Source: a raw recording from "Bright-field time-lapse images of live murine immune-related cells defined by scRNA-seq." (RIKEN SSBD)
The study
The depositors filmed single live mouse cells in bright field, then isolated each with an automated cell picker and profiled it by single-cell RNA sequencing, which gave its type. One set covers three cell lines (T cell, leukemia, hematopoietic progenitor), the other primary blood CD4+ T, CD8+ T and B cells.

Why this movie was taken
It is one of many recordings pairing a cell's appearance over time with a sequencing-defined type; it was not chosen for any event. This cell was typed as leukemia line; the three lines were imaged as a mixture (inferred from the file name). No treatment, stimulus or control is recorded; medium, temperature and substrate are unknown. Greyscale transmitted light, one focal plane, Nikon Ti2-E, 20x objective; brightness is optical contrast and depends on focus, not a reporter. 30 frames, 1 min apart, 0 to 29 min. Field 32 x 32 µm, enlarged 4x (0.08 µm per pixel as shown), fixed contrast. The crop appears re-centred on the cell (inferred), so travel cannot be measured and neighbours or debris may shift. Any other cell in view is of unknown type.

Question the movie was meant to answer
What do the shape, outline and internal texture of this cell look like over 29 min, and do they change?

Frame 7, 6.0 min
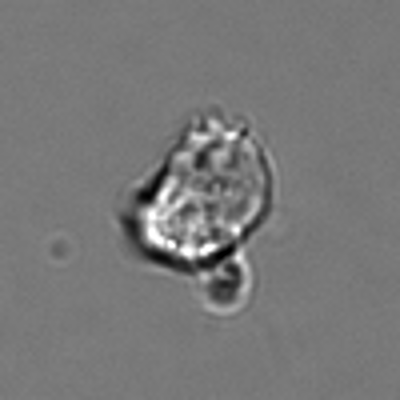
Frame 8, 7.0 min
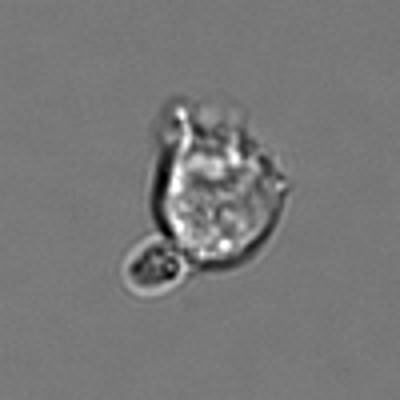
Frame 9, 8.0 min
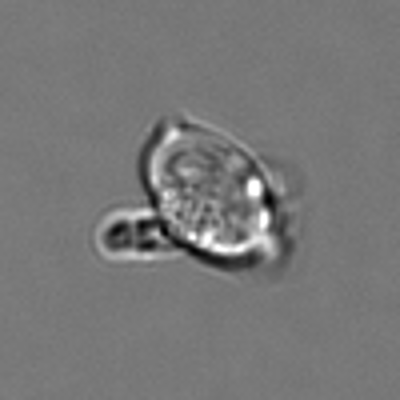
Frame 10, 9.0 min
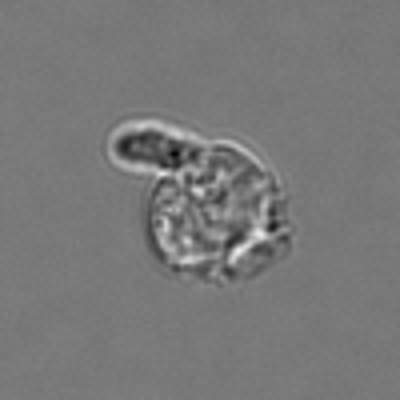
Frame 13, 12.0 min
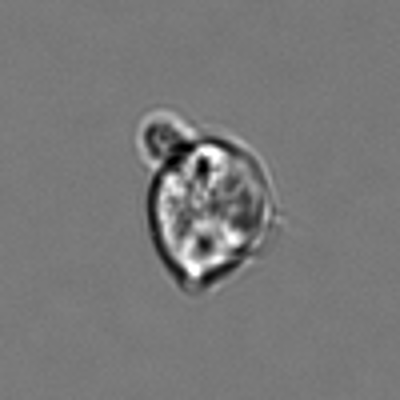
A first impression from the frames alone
The knob and the active side turn clockwise through nearly a full circle, then reverse. Seen: the knob's direction from the body centre wavers without net drift over 0-6 min. From about 6 to 23 min it then moves almost steadily clockwise as viewed, from below the body, past its left and top, to the right. By eye this is about 300 degrees in 17 min, roughly 18 degrees/min with pauses at 10-12 and 19-20 min. It then swings back by about 60 degrees by 29 min. The active margin travels the same way, from the top at 3-6 min to the bottom at 10-15 and the left at 18-23, then back to the bottom. The notes treat turns minute by minute and miss this sustained handedness. Inference: the cell may be circling as it crawls, pivoting on a poorly adherent body, or being spun by flow or contact. Random turning could also give one long run in a single cell.

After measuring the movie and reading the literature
One leukemia cell's knob swings clockwise, partly back
In one leukemia cell, a small knob that is probably its tail swung about 300 degrees clockwise in 17 minutes, in a few abrupt turns, and then came back about 70 degrees; none of five other movies showed a comparable turn, and what drives it, or whether it is more than chance, is not settled.

In 1 of 1 cell examined for this finding, the knob's turn is real; in 0 of 5 other movies does a comparable turn occur. The tests that would explain it, namely stage coordinates for circling, a rear marker, and many cells for handedness, cannot be run here, and the front-rear test that could be run was inconclusive.

A crawling white blood cell has a ruffling front and a rear that can form a knob, the uropod. This cell carries a knob 6.5-8.8 um from the body centre in all 30 frames. It points down for six minutes, then passes left, top and right, 297 degrees clockwise by 23 min, and returns 70 degrees. The first reader's numbers hold, but not 'steadily': five one-minute swings make up three quarters of the turn, and 6 of 17 steps hardly move. Re-centring the crop shifts the image without rotating it, so it cannot produce this.

Did the active side turn too? By eye, mostly. In shuffled, rotated panels, 25 of 28 marked fronts lay in the half away from the knob, 18 of 18 during the turn. However, the mask showed where the knob had been, and marking anything in the far half would score as well (p = 0.27). An automatic front was near chance, and in the first three minutes the front lay on the knob's side. So this part is only weakly supported.

Is the run more than chance? Step sign-flips give p = 0.018, or 0.054 allowing for three tailed leukemia cells. A walk with the persistence seen in this movie gives 0.13, but that value comes from the same track, and the other two cells' angles are anti-persistent. The answer is therefore open. Those two cells keep their tails within 52 and 91 degrees and net slightly the other way; with the reversal, this speaks against a fixed handedness. A progenitor bulge drifting clockwise is one partial resemblance.

I favour active, bursty re-orientation of a polarised cell (about 60%). A faint fibre trailing from the knob before and at the end of the turn, and from 2 of 2 other free tailed leukemia cells, fits a rear attached to the dish. Passive tumbling (about 25%) remains possible: no neighbour is in view and texture changes too fast to show solid rotation. Whether the fibre controls turning is untested, and the reversal happened with it visible.

The record is silent and no paper was found. The nearest opened paper, PMC2808253, describes uropods that set the axis, turning after drug treatment, and attached tails. What remains is one measured example of familiar behaviour.

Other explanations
1. Passive spin or tumbling by flow, contact or stage motion of a poorly attached cell: about 25%. For: abrupt bursts, and a passive spin would also carry front and rear together. Against: reversal and still minutes, neither decisive. Untestable: the only particle is in view at 2-6 min, before the turn; no neighbour is visible; interior texture loses correlation within 1 min even at zero knob step, so rigid rotation cannot be judged.
2. Intrinsic handedness: about 5%. For: 14 of 17 clockwise steps; sign-flip p = 0.018 (0.054 for three cells); a progenitor bulge also drifts clockwise. Against: 70-deg reversal in the same cell; two other tailed cells net +12 and +21 deg (0 of 2 clockwise).
3. Knob slides around a body that does not turn, e.g. an attached vesicle, bleb or debris: about 10%. For: front alignment is not securely shown, and no marker identifies the knob. Against: ruffles usually lie in the far half, and the trailing fibre fits a rear. It would not alter the measured knob angle.
4. Trailing fibre holds the axis and its loss frees it: an addition to the main account, about 10-15%. For: fibre seen by eye before and at the end of the turn; little net tail turning in two fibre-bearing cells. Against: only 1, 2 and 3 step pairs per movie have the fibre scored at both ends; the +33-deg step and the rest of the reversal occur with the fibre visible.
5. Tracking or identity error: about 3-5%.

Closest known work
Nearest opened: PMC2808253 (passages read). T cells including the leukemic line CCRF-CEM, with lamellipodium and uropod; the stable uropod is said to dictate the migration axis; nocodazole gives unstable polarity and frequent turning; with ROCK inhibition tails stay attached while a ruffling front moves on. Same: rear knob, turning, tail attachment. Differs: drug treatment, human cells on ICAM-1. Left as new: only a measured near-full-circle swing of one persistent knob in one undisturbed mouse leukemia cell, a descriptive detail.
PMC9763939 (passages read): polarised B-leukemia cells with uropods under confinement; no axis rotation in the passages.
PMC7010256 (passages read): CLL cells polarise spontaneously, with leading edge and uropod; no turning dynamics in the passages.
PMC3808352 (passages read): neutrophils with a thin anchored tail; supports the fibre reading; no rotation in the passages.
PMC7465517 (passages read): Dictyostelium polarity memory and non-random pseudopods.
Not opened, abstracts only: PMC10942803 and PMC6527183 (chirality of myoblasts and endothelial cells on micropatterns), PMC7850500 (amoeboid migration as persistent random walk).

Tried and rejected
Interior polar cross-correlation for rigid rotation: recovers a synthetic 40-deg turn exactly (0.82) and within 14 deg after a centre shift (0.30-0.56), but real frames average 0.04 at the knob step and are often low at zero step, so uninformative. Automatic front from shape: close to its exclusion bias. Partly blind front marking: beats random avoidance of the masked bite (p = 0.0005) and all 29 circular shifts, but not a far-half marking bias (p = 0.27), so demoted from evidence to support. Front deviation predicting next knob step: rho -0.07, p 0.73. Fibre presence versus step size: too few pairs. Persistence null: partly circular, and other cells show negative lag-1 values. First fibre script returned no output and was rewritten.
Processing: knob angle does not depend on crop position, and re-centring only translates the image, so it cannot create rotation. There is no projection or averaging. Frame-by-frame image rotation by the depositors is not recorded and seems unlikely; 1-min sampling could hide motion between frames. The 4x enlargement cannot create a 300-deg swing; focus changes do affect fibre visibility and front appearance.

